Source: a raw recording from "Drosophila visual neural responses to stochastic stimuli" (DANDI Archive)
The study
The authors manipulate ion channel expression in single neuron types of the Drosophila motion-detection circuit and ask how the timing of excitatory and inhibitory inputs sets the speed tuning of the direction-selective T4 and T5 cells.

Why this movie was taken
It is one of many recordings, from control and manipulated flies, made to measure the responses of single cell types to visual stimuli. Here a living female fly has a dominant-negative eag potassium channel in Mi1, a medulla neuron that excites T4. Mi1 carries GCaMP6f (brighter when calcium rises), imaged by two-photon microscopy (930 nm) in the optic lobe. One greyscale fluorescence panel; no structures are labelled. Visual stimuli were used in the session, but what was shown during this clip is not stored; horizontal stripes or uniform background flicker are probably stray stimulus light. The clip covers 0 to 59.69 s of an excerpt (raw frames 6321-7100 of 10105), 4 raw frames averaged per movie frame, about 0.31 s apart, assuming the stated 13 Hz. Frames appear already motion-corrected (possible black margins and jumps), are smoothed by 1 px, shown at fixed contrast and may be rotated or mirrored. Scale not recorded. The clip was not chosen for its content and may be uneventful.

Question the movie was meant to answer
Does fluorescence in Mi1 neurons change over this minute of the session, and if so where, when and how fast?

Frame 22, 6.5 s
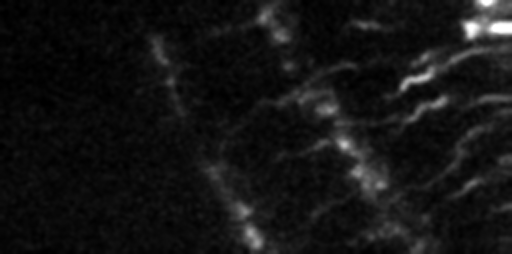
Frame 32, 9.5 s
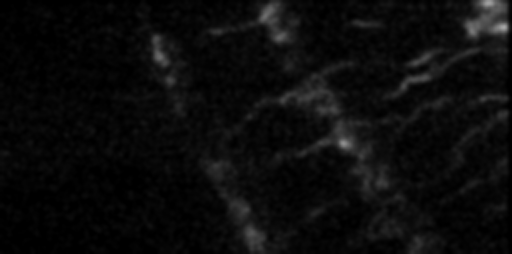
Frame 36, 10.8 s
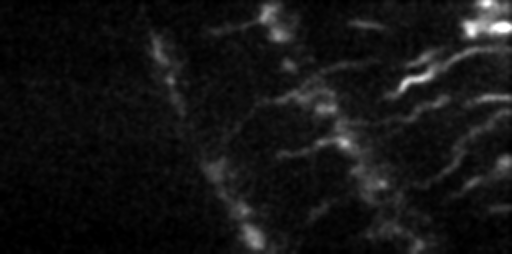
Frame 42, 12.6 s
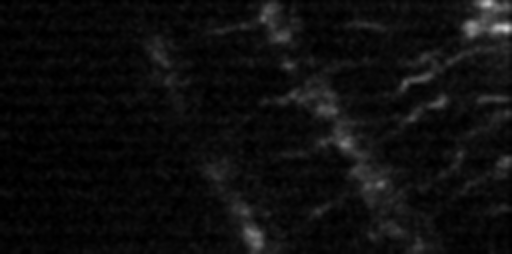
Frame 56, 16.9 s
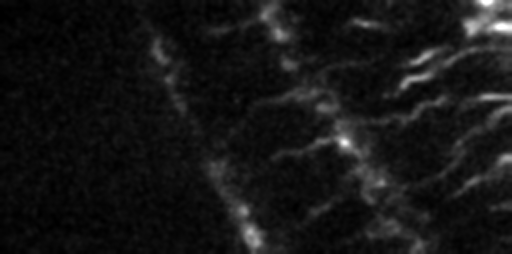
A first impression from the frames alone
Cell-body fibre rebrightens about 2 to 2.5 s after each strengthening of the stray light, opposite in phase to the arbors. The notes treat fibre swings as irregular focus drift. Put in order, the winding fibre dims near stripe onset and is bright again at about 4.0, 13.5, 23.7, 33.5, 43.4 and 53.8 s. Stripe onsets were near 1.5-2, 11.4, 21.5, 31.4, 41.5 and 51.4 s. Most arbor stretches stay low at these times. This looks like a second, delayed component locked to the 10 s cycle. Inference: the brain may move reproducibly after the stimulus change, which would contaminate the arbor steps too. Otherwise this fibre may belong to a Mi1 whose column sees the opposite light change, or the soma-side neurite may carry a delayed calcium rebound. The fibre has other peaks as well, so the locking could partly be selection.

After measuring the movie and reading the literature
Nerve fibre's delayed return is irregular cell activity
In one fly, a visual neuron's fibre dimmed and then brightened again in all six light cycles, but without a fixed delay, and three of eight fibres were clearly matched to their own patch of branches, so such changes look like activity of single cells rather than a shared rebound or a shift of the brain.

What speaks against a strong claim comes first. The reader's fibre was picked after viewing, and its delayed rise does not survive correction over eight fibres (p=0.066 and 0.108). Motion terms account for 24% of its stripe-epoch variance and about a third of the rise. No axial marker or stimulus log exists, and the source paper could not be opened.

What is seen: the fibre dims at stripe onset and is brighter at 2-3.2 s than at 0.5-1.7 s in 6 of 6 cycles, also after motion regression. The peak has no fixed delay: maxima fall from 2.3 to 4.3 s, and the time courses do not repeat. Two other fibres, fibB and fibE, rise in 5 of 6 cycles and do survive correction; five of eight fibres show no corrected effect besides the reader's own (fibA outer, fibA2, fibC, fibD, fibTop).

The firmest result is that some fibre swings are single-cell signals. For 3 of 8 fibres an arbor patch chosen from 243 candidates in the first three stripe epochs predicted the last three with r=0.85-0.92 after removal of the common signal. The match is weaker in stripe-free epochs for two of them (0.35, 0.26). The reader's own fibre found no arbor partner, so its single-cell nature rests on weaker evidence: constant width and a course independent of its neighbours. That also means 'opposite to the arbors' compares it with other cells; raw correlations are about zero or positive, though two residual ones are negative.

The stripes probably mark steady light between flicker bouts. Background varies less in stripe epochs in 6 of 6 movies, and in this clip leads fluorescence by a frame in 15 of 16 regions. Against this, other movies peak at lag 0, a weak correlation persists in stripe epochs, and in 2 of 6 movies fluorescence is higher during stripes. A related study uses typically 5 s uniform intervals.

Could processing have produced it? Averaging four raw frames limits timing to about 0.31 s, hides faster flicker and can blur jitter into brightness; it cannot by itself lock a rise to 10 s cycles or pair distant structures. One optical plane leaves out partners above and below. The excerpt gives only six cycles, so chance remains a serious rival.

No field-wide rise appears in 0 of 5 other movies' favour: pooled values are negative in four and +0.05 in one. Nothing ties this to eag. Mi1 calcium following light is known. This is a modest correction: neither a rebound nor drift is needed, and the cause of the dip is untested.

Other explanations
Chance selection of one fibre and window (about 20%). For: family-wise p 0.066-0.108, no repeating time course. Against: 6 of 6 cycles.
Reproducible movement (about 12%). For: motion terms explain 24% of stripe-epoch variance and about a third of the rise; brightness falls with displacement. Against: 6 of 6 rises remain after regression; mean shift is no larger in the dip than in recovery (0.34 vs 0.38 px); fibre width 3.31 px bright vs 3.25 dim; the inner and outer stretches differ (r 0.35-0.43) while parts of the inner one agree (0.93-0.96). Axial movement needs a calcium-insensitive marker; none exists, and no defocus positive control was possible.
Soma-side delayed rebound (about 5%). Against: no overshoot above pre-onset (1.06 vs 1.14), no fixed time; fibB rises with its arbor patch. Not directly testable for fibA, whose patch was not found.
Column seeing the opposite light change (about 3%). Against: fibA follows background with positive sign at +1 frame, r 0.65, as the arbors do. This rests on background being a light proxy.

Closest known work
Nearest, PMC13211874 (opened, passages): Mi1 GCaMP6f two-photon imaging in axon terminals; transient rise to light onset, then a plateau, then a change at offset. Same: cell type, indicator, light-following calcium. Differs: flashes, terminals, no fibre-to-arbor pairing or recovery in constant light in the passages read. Left as new here: only the description of 3 of 8 fibres paired with patches and 2 corrected fibre rises in one clip.
PMC10522332 (opened, passages): behaviour study with uniform mean-luminance periods, typically 5 s, around stimuli; supports the timing inference only.
PMC6079023 (opened, passages): Mi1 calcium can fall below rest on hyperpolarization; optogenetic drive.
PMC8371135 (opened, passages): Tm9/Tm4/T5 imaging with a grey background before noise; not Mi1.
PMC7485980 (search result only, not opened).

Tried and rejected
Fixed 2-2.5 s peak: not supported. Pure motion or focus: not supported, though motion explains part. Opposite-polarity column: not supported. Every fibre pairing with its arbor: fails for 4 of 8 including the reader's, one weak. General delayed rise: 0 of 5 other movies. Light drive lowering fluorescence in stripes everywhere: fails in 2 of 6. Background as a clean light proxy: fails in other4 (lag 0, r 0.91) and is doubtful in the other four. other5 was redone after an invalid result.

